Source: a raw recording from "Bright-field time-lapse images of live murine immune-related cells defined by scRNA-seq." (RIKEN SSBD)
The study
The depositors filmed single live mouse cells without labels, then isolated each with an automated cell picker and assigned its type by single-cell RNA sequencing. One set covers three cell lines (T cell, leukemia, hematopoietic progenitor); the other, which includes this movie, covers primary peripheral blood mononuclear cells (CD4+ T, CD8+ T and B cells).

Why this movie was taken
It is one recording of many in a collection pairing the live appearance of individual cells with a sequencing-based identity. It was not chosen for any event and may be uneventful. This cell was typed as a B cell. No treatment, stimulus or control is recorded; medium, temperature and substrate are unknown. Imaging is greyscale bright field on a Nikon Ti2-E, 20x objective, one focal plane; brightness is optical contrast that depends on focus, not a reporter. There are 30 frames, 1 min apart, 0 to 29 min. The single panel is a 32 x 32 µm crop, enlarged 4x to 0.08 µm per pixel, with fixed contrast and no frames dropped or averaged. The crop appears re-centred on the cell in each frame (inferred), so travel cannot be measured. Any other cell in view is of unknown type.

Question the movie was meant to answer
What do the outline, size and internal texture of a live blood B cell look like over 29 min, and do they change?

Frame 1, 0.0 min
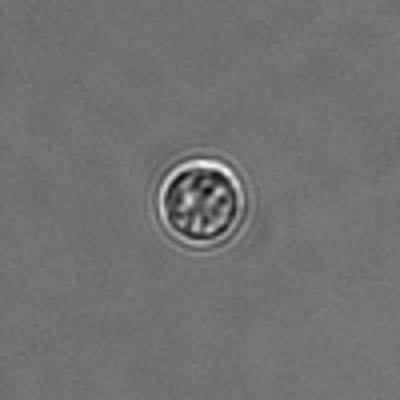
This is a single mouse blood B lymphocyte, later identified by its transcriptome. A resting B cell is mostly nucleus: condensed chromatin fills much of its volume, leaving a thin shell of cytoplasm with few mitochondria and little secretory membrane. Under the plasma membrane, cortical actin and myosin, linked to the membrane by ERM proteins, hold the surface under tension. In other work, B cells that meet chemokine, integrin ligand or surface-bound antigen break this symmetry, polarising into a front and rear uropod or spreading. With no recorded stimulus, this movie asks whether the cell's outline, size and interior stay steady over 29 min.

At the start the cell is rounded and unpolarised, about 6 to 7 µm across, as expected of a small, unactivated lymphocyte. Its smooth, nearly circular edge shows no lamellipodium, uropod or bleb, so the cortex is probably under even tension and the cell is weakly attached, if at all. The unbroken, sharply refracting rim suggests an intact membrane, though it cannot prove viability. The coarse interior mottling probably comes largely from clumped chromatin, with organelles and surface folds overlying it; one focal plane without label cannot separate them. No neighbour touches the cell.

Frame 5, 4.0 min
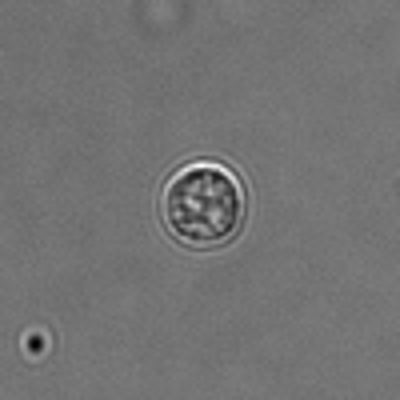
The B cell keeps its resting shape while it begins to travel and its interior is rearranged in view. It remains about 6 to 7 µm across and nearly round. The faint background texture shifts as one piece past the cell, by about 2 µm per minute up to 2 min and 6 to 8 µm per minute by 4 min, so the cell is probably moving across the dish, unless that texture belongs to the optics. Its mottling differs at every minute and no clump can be followed. Chromatin is unlikely to remodel this fast, since in other interphase cells its domains mostly jiggle by a fraction of a micrometre over minutes. More probably the whole cell tumbles; a free sphere this small would turn tens of degrees per minute by thermal motion alone. Rolling, nuclear rotation, organelle movement or a small focus shift could contribute, and one-minute sampling cannot separate them.

The cortex still seems to hold even tension, with no bleb, lamellipodium or uropod; a slight ovalness at 1 min is gone by 2 min. The brighter side of the rim keeps its direction while the interior changes, and lies opposite the direction of travel. It may be optical, but a small particle in view at 4 min has a much more even ring, so a real difference between the cell's two sides cannot be excluded.

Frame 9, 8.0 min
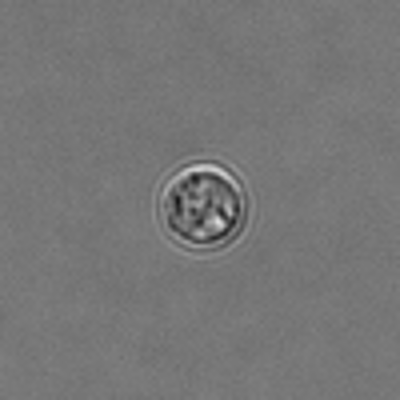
The B cell stays a tense, unpolarised sphere while it travels steadily. A small particle nearby shifts about 8 to 10 µm per minute relative to the cell along a nearly straight path until it leaves the view by 8 min. The faint background texture shifts with it by the same amount, so the cell is probably the one moving, in a nearly constant direction. Passive carriage by flow or a slight tilt would fit so straight a path. If the cell rolled without slipping, that rate would turn it nearly half a revolution each minute, enough to explain why its mottling is unrecognisable from one minute to the next. Yet another blood B cell from the same collection, which does not travel, also loses its pattern between most minutes, so the changing mottling does not show rolling; free tumbling or focus could do the same.

Active crawling is less likely but not excluded: naive B cells crawl at about 8 µm per minute in lymph-node follicles, but turn often (PMC9627044), and migrating lymphoid cells usually take a polarised shape with a front and uropod (PMC7010256), whereas this cell keeps its round outline and 6 to 7 µm size. Brighter patches on one side at 7 and 8 min may be unevenly placed cytoplasm or organelles turned into focus; they do not establish polarity.

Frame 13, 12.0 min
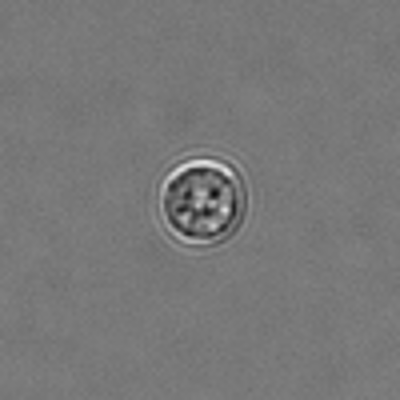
The B cell remains an unpolarised sphere through 12 min, although it is still being carried about 7 to 11 µm per minute past the background in nearly the same direction. Its outline stays nearly circular and about 6 to 7 µm across, with no sustained front, uropod or spreading, so its cortex still appears evenly tensed and nothing suggests marked swelling or shrinkage. Its mottling continues to change every minute. At 10 and 12 min several dark clumps surround a paler centre, but the different pattern at 11 min prevents matching them as the same structures. Rolling or free tumbling could bring new parts into view; neither is shown directly.

At 11 min only, a small dark feature about 1 µm wide abuts the cell on the leading half of its outline, and it is gone by 12 min with the edge smooth again. A particle fixed to the dish is unlikely, because nothing comparably dark lies ahead of the cell at 10 min or behind it at 12 min, where such a particle should appear. A brief bleb or small protrusion is more likely, since blebs in other cells can form and retract within a minute or two, but a floating particle is possible and one frame cannot settle it.

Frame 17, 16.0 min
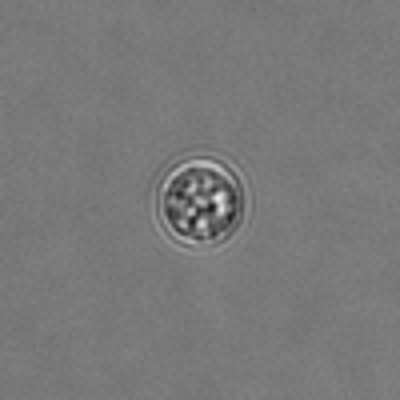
The B cell stays a resting, unpolarised sphere about 6 to 7 µm across, with no sign of spreading, front or uropod, so its cortex probably still holds even tension. Its interior again differs at every minute: a few large dark clumps at 12 and 13 min give way to finer, more numerous spots by 15 and 16 min. Chromatin is unlikely to have decondensed and redistributed this quickly without the cell enlarging. Rolling remains plausible, but the rim also weakens sharply at 14 min and only partly recovers, so the cell has probably shifted slightly in height or focus, exposing a different optical slice; this interval therefore does not test rolling cleanly.

At 14 and 15 min a thin, smoother crescent lies between the mottled interior and one edge, and it is no longer distinct at 16 min. It could be cytoplasm beside an off-centre nucleus, turned briefly into profile, but defocus could also produce it. It does not establish a protrusion or polarity.

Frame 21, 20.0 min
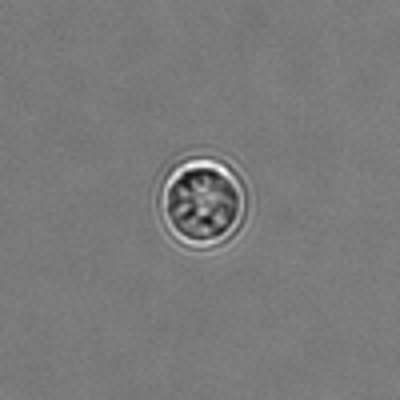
The B cell remains an unpolarised sphere about 6 to 7 µm across, and by 20 min its edge is again smooth and nearly circular. It still travels about 6 to 7 µm per minute past the background, slowing to about 5 by 20 min. Its mottling still differs every minute, which rolling or tumbling could cause, but changing rim strength, weakest at 17 min and strongest at 20 min, means that focal height probably changes too.

A smooth crescent again separates the mottled interior from one edge at 17 min, on the side facing the direction of travel, and is gone by 18 min. Its return modestly favours cytoplasm beside an off-centre nucleus, turning in and out of profile, but the rim is weak here as it was at 14 min, so defocus still competes.

At 19 min only, a very dark crescent lies just inside the same side and the neighbouring rim looks interrupted. A membrane fold, a small bleb, a thin protrusion or a particle against the cell could cause this. The intact outline one minute later argues against lasting rupture, spreading or uropod formation.

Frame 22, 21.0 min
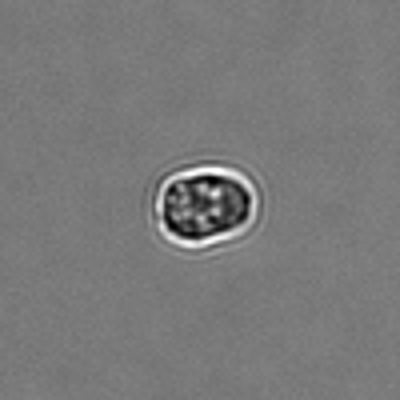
The B cell has lost its spherical symmetry: within one minute it lengthens from about 6.5 to 8 µm and narrows across its short axis. Its projected area rises only about a tenth, as expected when a sphere lengthens at constant volume, so it is probably redistributing its contents rather than swelling. A cell that had been oval and simply rolled onto its side should have looked oval repeatedly before, so a real deformation is more likely.

One end is now a broad, smoother lobe, while coarse mottling fills the rest, with shallow flattening or indentation of the outline between them. In the same minute the cell nearly stops its earlier straight travel and steps about 3 µm sideways, along its new long axis and away from the smooth lobe. The lobe is therefore probably at the rear, which favours brief polarisation with a uropod-like tail; a brief attachment that drew the cell out, or a large bleb driven by actomyosin contraction through a weaker cortex, could look similar. The smooth crescents at 14 and 17 min may have been smaller versions of the lobe, but that is a guess. The continuous outline and absence of a furrow give no sign of division. One frame cannot show whether the polarity will last.

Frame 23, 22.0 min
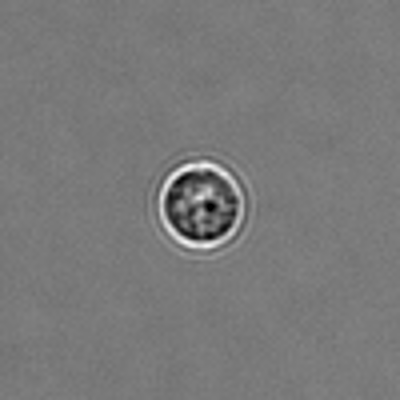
The B cell has undone its deformation within a minute and is again nearly circular, about 7 µm across, with the smooth lobe and the flattened flanks both gone. This favours a transient cortical event, such as a large bleb or a brief contraction, over a lasting switch to polarised migration. In blebs of other cells, actin reassembles under the bare membrane, ERM proteins re-anchor it and myosin pulls it back within a minute or two; something similar may have happened here, but the retraction fell between frames.

The elongated cell could instead have tipped end-on. That is less likely, because its circular outline is now wider than the roughly 6 µm short axis seen at 21 min, although its depth is unknown. The similar projected area argues against marked swelling or shrinkage.

A compact dark spot, about 1 µm wide, now lies near the cell's centre. It could be a chromatin clump, an organelle or a surface fold turned into focus; one frame cannot distinguish them.

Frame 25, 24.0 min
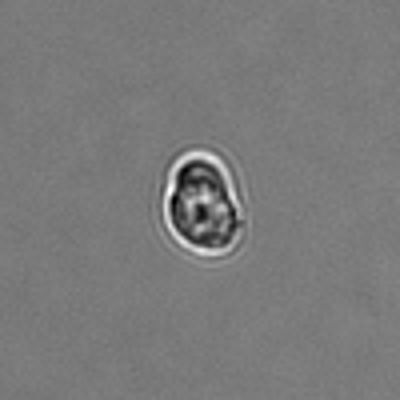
The B cell breaks its round symmetry again, so the event at 21 min was not isolated and its cortex now seems to deform repeatedly. It is still round at 23 min, about 6.5 µm across. By 24 min it is about 8 µm long and 6 µm wide, with a narrower lobe set off by shallow indentations on both flanks. The cell moves about 10 µm past the background in this minute, nearly along its long axis, and the lobe is at the trailing end, as the smooth lobe was at 21 min. A contractile, uropod-like rear would fit, with actomyosin narrowing the waist and pushing cytoplasm and perhaps part of the nucleus into the lobe; so would drag on a cell held back at that end, or a large bleb. The recurrence weakens my reading at 22 min of a single transient event, and an elongated cell tipping end-on also deserves more weight.

A dark spot stays near the centre from 22 to 24 min, but whether it is one structure is uncertain. The cell does not slow over this time, so firm attachment is unlikely. At 24 min a short dark projection, under 1 µm, also appears on the leading half of the wider body: a surface spike, tether or adherent particle.

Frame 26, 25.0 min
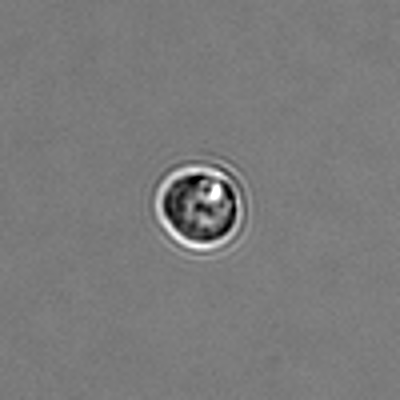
The B cell has pulled its lobe back within a minute and is nearly round again, so its cortex seems to be cycling between deformation and recovery without committing to a polarised shape. It still moves about 8 µm past the background in this minute in the same direction, so its travel does not depend on the elongated shape. It goes from about 8 by 6 µm to about 6.5 to 7 µm across, with the flank indentations gone. A sphere of that size would hold roughly the volume of the earlier elongated cell, which fits contents flowing back as a contracted waist relaxes or a large bleb is retracted. The cell could still have tipped end-on, but its outline is again wider than the former short axis, which favours real rounding.

A very bright spot, about 1 µm across with a small dark dot beside it, now lies just inside the edge. It may be a membrane fold or small bleb left by retraction, acting as a tiny lens, or a refractile vesicle or droplet. The spike at 24 min is gone. A dark central patch remains but is now irregular, so it cannot be matched securely to the earlier spot.

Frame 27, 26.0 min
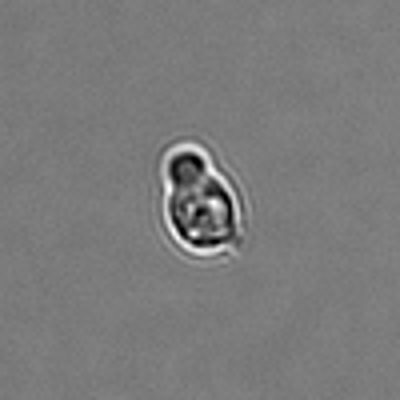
The B cell deforms for the third time in six minutes, and most strongly yet, drawing out a rounded lobe about 3 to 3.5 µm wide behind a distinct neck. The cell is now about 8.5 µm long and its main body about 6 µm wide, roughly the same total volume as the sphere at 25 min. It moves about 9 µm past the background in this minute, along its long axis, and the lobe trails. The lobe is smooth, while the mottling and the dark central patch stay in the body, so it is probably cytoplasm with the nucleus left in front. A smooth knob carried at the rear resembles a uropod: a CD8+ T cell crawling in the same collection carries one behind its body, with a thin, ragged margin in front. A bleb pushed out at the rear by actomyosin pressure, or a lobe stretched by drag, would look much the same in one frame.

At the leading end, the body forms a corner with a short projection about 1 µm long, perhaps a small protrusion at the front, an attachment or an adherent particle. Early apoptotic blebbing is also possible, though there is only one lobe and no sign of shrinkage or fragmentation. The round cell moved just as fast, so shape need not be what drives the travel. Only persistence of this axis would separate polarisation from another transient bleb.

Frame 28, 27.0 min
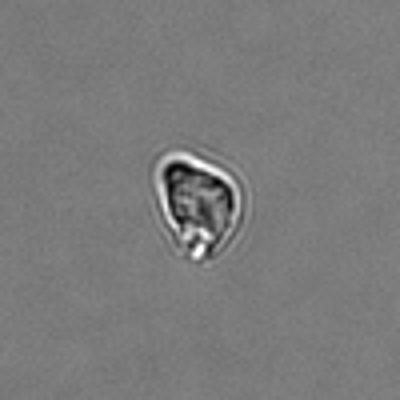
The B cell stays elongated for a second consecutive minute, the first time a deformation here has not been followed by rounding, so early polarisation gains ground over an isolated bleb. It again moves about 9 µm past the background, roughly along its long axis. The neck has gone, and the trailing lobe has merged into a broad rear with a rounded corner, mottled almost to its edge. The body has probably drawn the lobe's cytoplasm back in, or the nucleus has shifted toward it as the neck widened.

The leading end now tapers, making the cell a wedge about 8 µm long and 6 µm wide. It holds very bright patches and dark gaps, and the rim there is interrupted. Its position at the front makes a uropod unlikely; a ruffled or folded protrusion would fit, as would an attachment, vesicles or an adherent particle. The short projection at 26 min also lay at the leading end but cannot be matched securely. Shape and travel are now aligned for two minutes, which fits crawling, but the cell kept this course and speed while round, so passive carriage with a front-rear distortion is not excluded. There is still no fragmentation or clear shrinkage to favour apoptosis.

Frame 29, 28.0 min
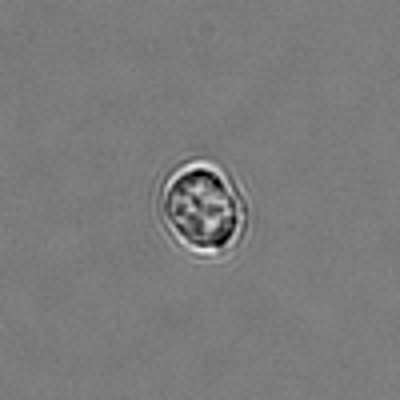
The B cell abandons its wedge shape within a minute and returns to a compact, slightly oval form about 7 by 6 µm, so the polarity that seemed to be gaining ground at 27 min did not hold. It still moves about 10 µm past the background in this minute, and its remaining long axis lies close to that direction. The tapered leading end has rounded off, and its very bright patches and gaps in the rim are gone. This favours a protrusion or folded membrane that was withdrawn, or a loosely held particle that was lost, over a stable front. Because the cell travels as fast when compact as when drawn out, the shape changes are unlikely to be its only source of motion. Repeated, short-lived polarisation or blebbing, with recovery each time, fits better than sustained polarity, although tipping of an elongated cell could exaggerate the rounding.

Recovery is incomplete: one flank bulges gently, with a thin, pale crescent outside the dark interior edge. This may be a shallow cytoplasmic lobe, a remnant of the deformation, or defocus. Coarse dark clumps again fill most of the cell, as expected if the chromatin-rich nucleus occupies the focal plane. No fragments or shrinkage point to apoptosis, but recovery alone does not exclude it, since early apoptotic blebs can also retract.

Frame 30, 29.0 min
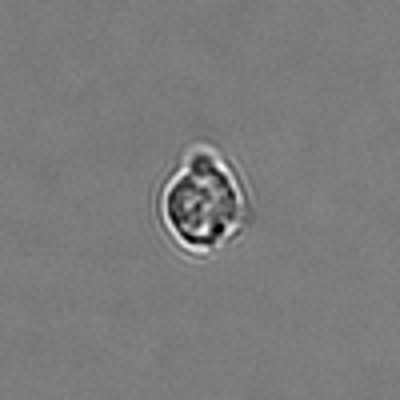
The B cell deforms a fourth time in nine minutes, so its cortex remains unstable when the recording ends. A smooth, rounded lobe under 3 µm wide now bulges from one end, lengthening the cell from about 7 to 8 µm, while the mottled, probably nucleus-filled body stays about 6 µm wide. The lobe is once more at the trailing end, directly opposite the 8 µm step the cell takes in this minute. A small bleb or a forming uropod-like rear fits best, with actomyosin contraction pushing cytoplasm back beyond the nucleus. An adherent particle is less likely, because the rim curves continuously around the lobe.

On the leading side, a very dark spot about 1 µm wide lies beside an interrupted rim, as the front was disturbed at 27 min. A small protrusion or attachment there is possible, but so is a vesicle or particle.

Over 29 min the cell travelled about 220 µm along a nearly straight course, and from 21 min a mostly round outline gave way to repeated, largely reversible elongation along that course without marked swelling. So straight a path, kept in round and elongated states alike, suggests passive carriage for much of it; the repeated alignment suggests that unstable front-rear polarity, or drag on an attached cell, is added late. Handling stress or early death remains possible, since early apoptotic blebs can also form and retract (PMC6414319).

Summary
A resting B cell is mostly nucleus inside thin cytoplasm, enclosed by an actomyosin cortex tied to the plasma membrane. Even cortical tension rounds the cell. Polarised lymphocytes instead form a leading edge and a contractile rear uropod (PMC3428288), while in blebbing cells a local weakening lets cytoplasm bulge until a new cortex retracts it over 1 to 2 min (PMC4632591).

From 0 to 20 min this cell stayed nearly spherical, about 6 to 7 µm across, while its mottling changed every minute. Measured against the faint background texture, and against a particle that moved with that texture, the cell travelled about 2 µm per minute at first and then mostly 5 to 12, almost straight, for about 220 µm in all. Flow or tilt probably carried it for much of this; if the texture belongs to the optics, movement of the dish would be an alternative.

From 21 min the cell deformed repeatedly. It lengthened to about 8 µm at 21 and 24 min and rounded at 22 and 25 min. At 26 min it formed a necked lobe, became a wedge at 27 min, mostly recovered at 28 min, and bulged again at 29 min. Each time its long axis lay close to its direction of travel, with the smooth lobe behind. Unstable front-rear polarity with a uropod-like tail, or drag on a briefly attached cell, fits this better than randomly placed blebs; stress or early death remains possible.

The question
The movie answers this partly. The outline does change: it is smooth and nearly circular at 0 and 12 min, round again at 22 min, but lobed at 26 and 29 min. Overall size shows no marked change; the cell lengthens from 6 to 7 µm to 8 to 8.5 µm while narrowing, although volume cannot be measured without depth. The interior is coarsely mottled, and its pattern differs between minutes throughout, including 0, 12 and 22 min. Whether its contents truly rearrange is unresolved. Rolling is not shown, because another B cell of the collection that did not travel also loses its pattern between most minutes; tumbling, focus and one-minute sampling mix together. Brief tapers or lobes also appear in another B cell of the collection, so they are not unique to this one, but a few cells cannot show what is typical.

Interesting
1. The cell switched from about 20 min of roundness to repeated, reversible deformation, with a near stop and sideways step at 21 min. Its speed was otherwise similar before and after. This could mean adhesion-triggered polarisation, accumulated light or handling stress, or early apoptosis. I am confident of the switch but not its cause. Annexin V with a viability dye, varied light dose, and non-adhesive versus ICAM-1 surfaces would help separate these.

2. The lobes at 21, 24, 26 and 29 min all trailed, and the disturbed edges at 26, 27 and 29 min lay on the leading side. At 21 min the elongation followed even the sideways step. A CD8+ T cell crawling in the same collection also carries a smooth knob behind and a ragged margin in front. My confidence in the alignment is fairly high, but low to moderate that it reflects crawling, because the cell moved as fast when round. Imaging myosin, ezrin and the centrosome every few seconds, with interference reflection for contact and beads to report flow, would test it.

3. The smooth lobe at 26 min appears to exclude the mottled, probably nuclear material, suggesting a cytoplasmic rear with the nucleus ahead of it. I am moderately sure of the texture difference, less of its identity. DNA and F-actin labels in three dimensions, with and without myosin inhibition by para-nitroblebbistatin, would test nuclear exclusion and whether contraction forms the lobe.

